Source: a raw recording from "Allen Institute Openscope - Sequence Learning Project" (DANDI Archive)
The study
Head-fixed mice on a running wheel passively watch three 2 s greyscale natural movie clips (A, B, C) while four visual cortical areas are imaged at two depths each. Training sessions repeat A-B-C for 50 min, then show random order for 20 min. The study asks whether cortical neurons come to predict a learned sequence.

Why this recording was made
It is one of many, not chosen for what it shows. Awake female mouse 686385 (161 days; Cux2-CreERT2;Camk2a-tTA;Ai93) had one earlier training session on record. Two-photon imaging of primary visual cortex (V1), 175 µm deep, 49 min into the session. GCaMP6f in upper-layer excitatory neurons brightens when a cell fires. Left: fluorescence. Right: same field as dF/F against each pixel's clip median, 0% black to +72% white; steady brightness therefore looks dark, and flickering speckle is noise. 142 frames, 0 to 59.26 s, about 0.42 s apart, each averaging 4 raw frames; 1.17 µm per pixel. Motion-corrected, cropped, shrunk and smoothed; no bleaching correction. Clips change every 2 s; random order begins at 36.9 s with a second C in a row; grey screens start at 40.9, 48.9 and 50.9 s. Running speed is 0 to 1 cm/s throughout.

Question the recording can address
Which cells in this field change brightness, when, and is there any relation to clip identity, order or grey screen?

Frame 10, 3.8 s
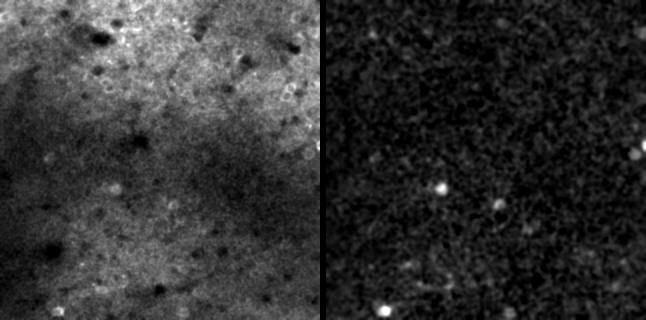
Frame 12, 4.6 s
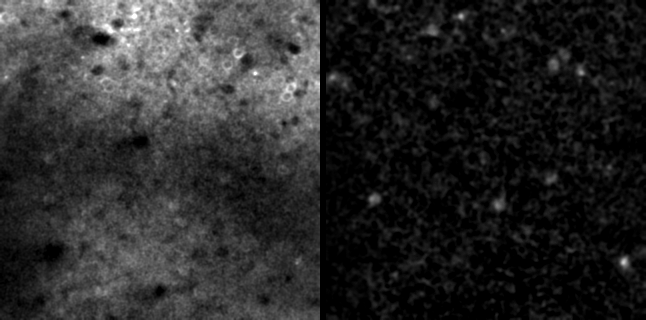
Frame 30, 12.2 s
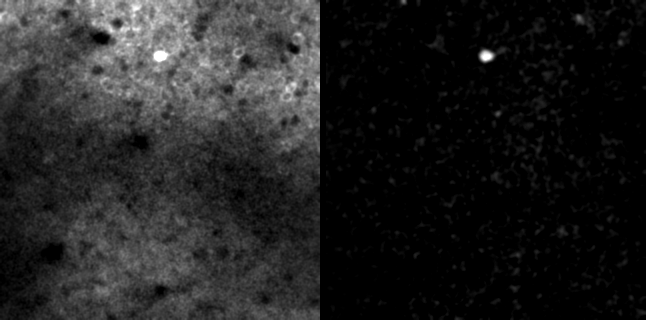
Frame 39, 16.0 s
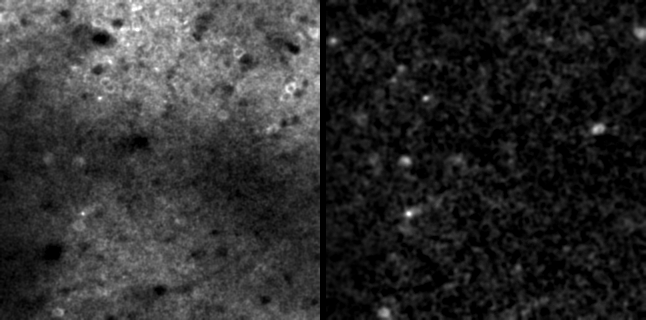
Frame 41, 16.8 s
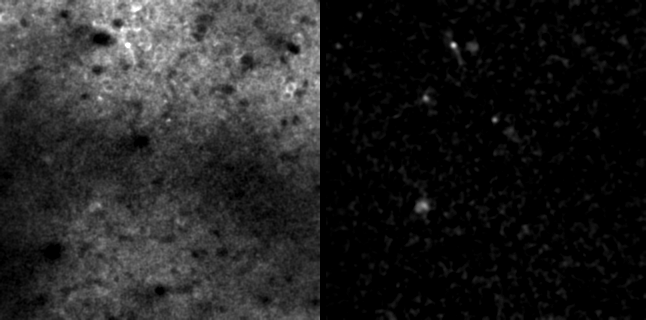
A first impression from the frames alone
Shared neuropil activity rises midway through B and falls before the clip ends. Frames: the diffuse signal rises above its median in all seven B's seen to their middle (clear at 3.8, 16.0, 22.3 and 34.0 s; weaker at 27.7 and 56.3 s). It falls back near the clip's end, by 16.8 and 22.7 s for example. The B at 54.9 s follows C, out of trained order, and still shows a rise. Vessels and quiet somata keep their pattern. Inference: a moment in B drives many dendrites, axons and out-of-focus cells together, although few somata in the plane fire. A movie-locked pupil, whisker or arousal event would look the same. The summary records the same timing in this mouse's recordings three days earlier and later, which cannot be checked in these frames.

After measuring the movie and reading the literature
Background glow rises midway through movie clip B
The diffuse glow between nerve cells in mouse visual cortex rose by a few percent midway through movie clip B in 44 of 46 showings across two mice, which probably reflects the pooled response of many fine nerve fibres to the clip, although eye and arousal effects could not be tested.

What cannot be tested comes first: these files hold no pupil, face or axial-position record and not the clips themselves, so the cause of the signal is inferred.

The event itself is real. In the main V1 clip the masked neuropil goes from -1.9% early in B to +3.7% at 1 s and back to 0 by 1.8 s, in 7 of 7 B's. The three brightest frames, at 3.8, 16.0 and 22.3 s, all fall there. It is in the left panel, survives without detrending, covers the whole field with one sign, and is not lateral motion. Across six movies and two mice, 44 of 46 B's rise. The weak case is AM before training: 8 of 10, only 0.5%.

The rise is not a property of B alone. Neuropil falls through A as reliably, which the reader could not see because the dF/F panel shows increases only. In the main clip two grey screens after A also rise, by 5.0% on average, nearly as much as B. Regressing out the starting level cuts the B effect from 5.3 to 2.9%, but an effect remains in 6 of 6 movies. B rises without A before it in 1 of 1 in V1, 4 of 4 in LM and AM after training and 8 of 10 in AM before training. The trained order is therefore not needed, though V1 alone would not show that. C has a reliable course only in LM and AM after training, and in 0 of 3 V1 movies.

Stray screen light is the main technical rival. In V1 the change follows tissue structure, and unclipped vessel pixels change 53-59% as much as their surroundings in 3 of 3 movies. That rules out light alone there, not a partial share. The LM spatial test is compatible with additive light, and AM could not be tested that way. The same AM field with the same clips changed 12 raw units one day and 69 the next, which a constant leak would not do.

The best reading is a pooled visual response of neuropil. Dendrites, axons and out-of-focus cells were not separated, and blur from active somata may contribute.

Neuropil that responds reliably to vision is published for gratings (PMC5519560), and reliable bulk responses to repeated natural movies for widefield imaging (PMC7366664). Only the timing for these clips is new. The AM amplitude difference is one field in one mouse, with depth, time in session and arousal unmatched; it is a lead, not evidence of learning.

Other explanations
(a) Rebound from the A trough: real contributor in main (grey after A 5.0%, n=2; LM grey after A 1.1% v B after A 2.8%; AM 0.4% v 3.0%). About 8% as the whole cause, since B also rises without A before it.
(b) Movie-locked pupil, whisker or arousal change: untestable here; about 10% as main driver. Running is 0-1 cm/s in main. Different C responses and B peak times (0.7 s AM, 1.1-1.3 s V1) argue against one global signal, but the areas come from different mice.
(c) Screen light at the detector, about 5%. For: field-wide, clip-locked; LM fine-scale slope -0.17 (CI -1.30 to 0.74), compatible with pure additive light, and coarse LM slope 0.04; no unclipped vessel pixels in LM or AM. Against: V1 fine-scale slopes 0.71, 0.86, 1.33 (0 additive, 1 multiplicative), all intervals above 0; vessel ratios cap a leak at about 55% of the V1 change; the same AM field (r 0.94) with the same clips gives 12 raw units one day and 69 the next.
(d) Motion, about 2%: lateral excluded at 0.05 px SD; axial only argued against by uniform sign.
(e) Blood-volume absorption shaping the falls: not tested.
(f) Learned prediction: not needed.

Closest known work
Nearest: PMC5519560 (passages opened). Two-photon OGB/GCaMP6s, mouse V1 layer 2/3; neuropil responses to gratings are strongly modulated, more reliable than somata; noise correlations coherent to at least 200 µm. Same: reliable, shared, visually driven neuropil. Differs: gratings, V1 only.
PMC7366664 (passages opened): widefield GCaMP6s; pixels across mouse visual cortex respond reliably to repeated natural movies, V1 uniformly, AM and others less. Same: bulk calcium locked to movie time. Differs: widefield; two-photon neuropil was subtracted.
PMC8397750 (passages opened): V1 two-photon natural movie across weeks; neuropil used for correction.
PMC12334691 (not opened; abstract): pupil constriction from light drives retinal activity relayed to visual cortex; supports the pupil rival.
Left as new: only the timing for these particular clips in these mice and areas.

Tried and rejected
Lateral motion. Detrending as the cause: same counts without it. Pure additive light in V1. Trained order. A first vessel test was biased because several vessels sit on the display floor; with never-clipped pixels the vessel change rose to 53-59% of the ring, weakening that evidence. Coarse brightness scaling is ambiguous: intercepts of 333 and 249 raw units in two V1 movies would fit a partial additive component, shadows or haze. AM fine-scale slopes (7.95 and -3.21) have intervals too wide to use. Withdrawn after rechecking: that every clip has its own reliable time course.
Processing: each frame averages 4 raw frames (0.42 s), so sharp onsets cannot be timed. The right panel's clipping hides falls but did not create the rise, which is in the left panel. Display floor clipping affects about 1% of AM mask samples. Smoothing spreads soma light into neighbouring pixels. A 59 s excerpt cannot create a lock to B in 6 of 6 movies, but gives few B's per context.

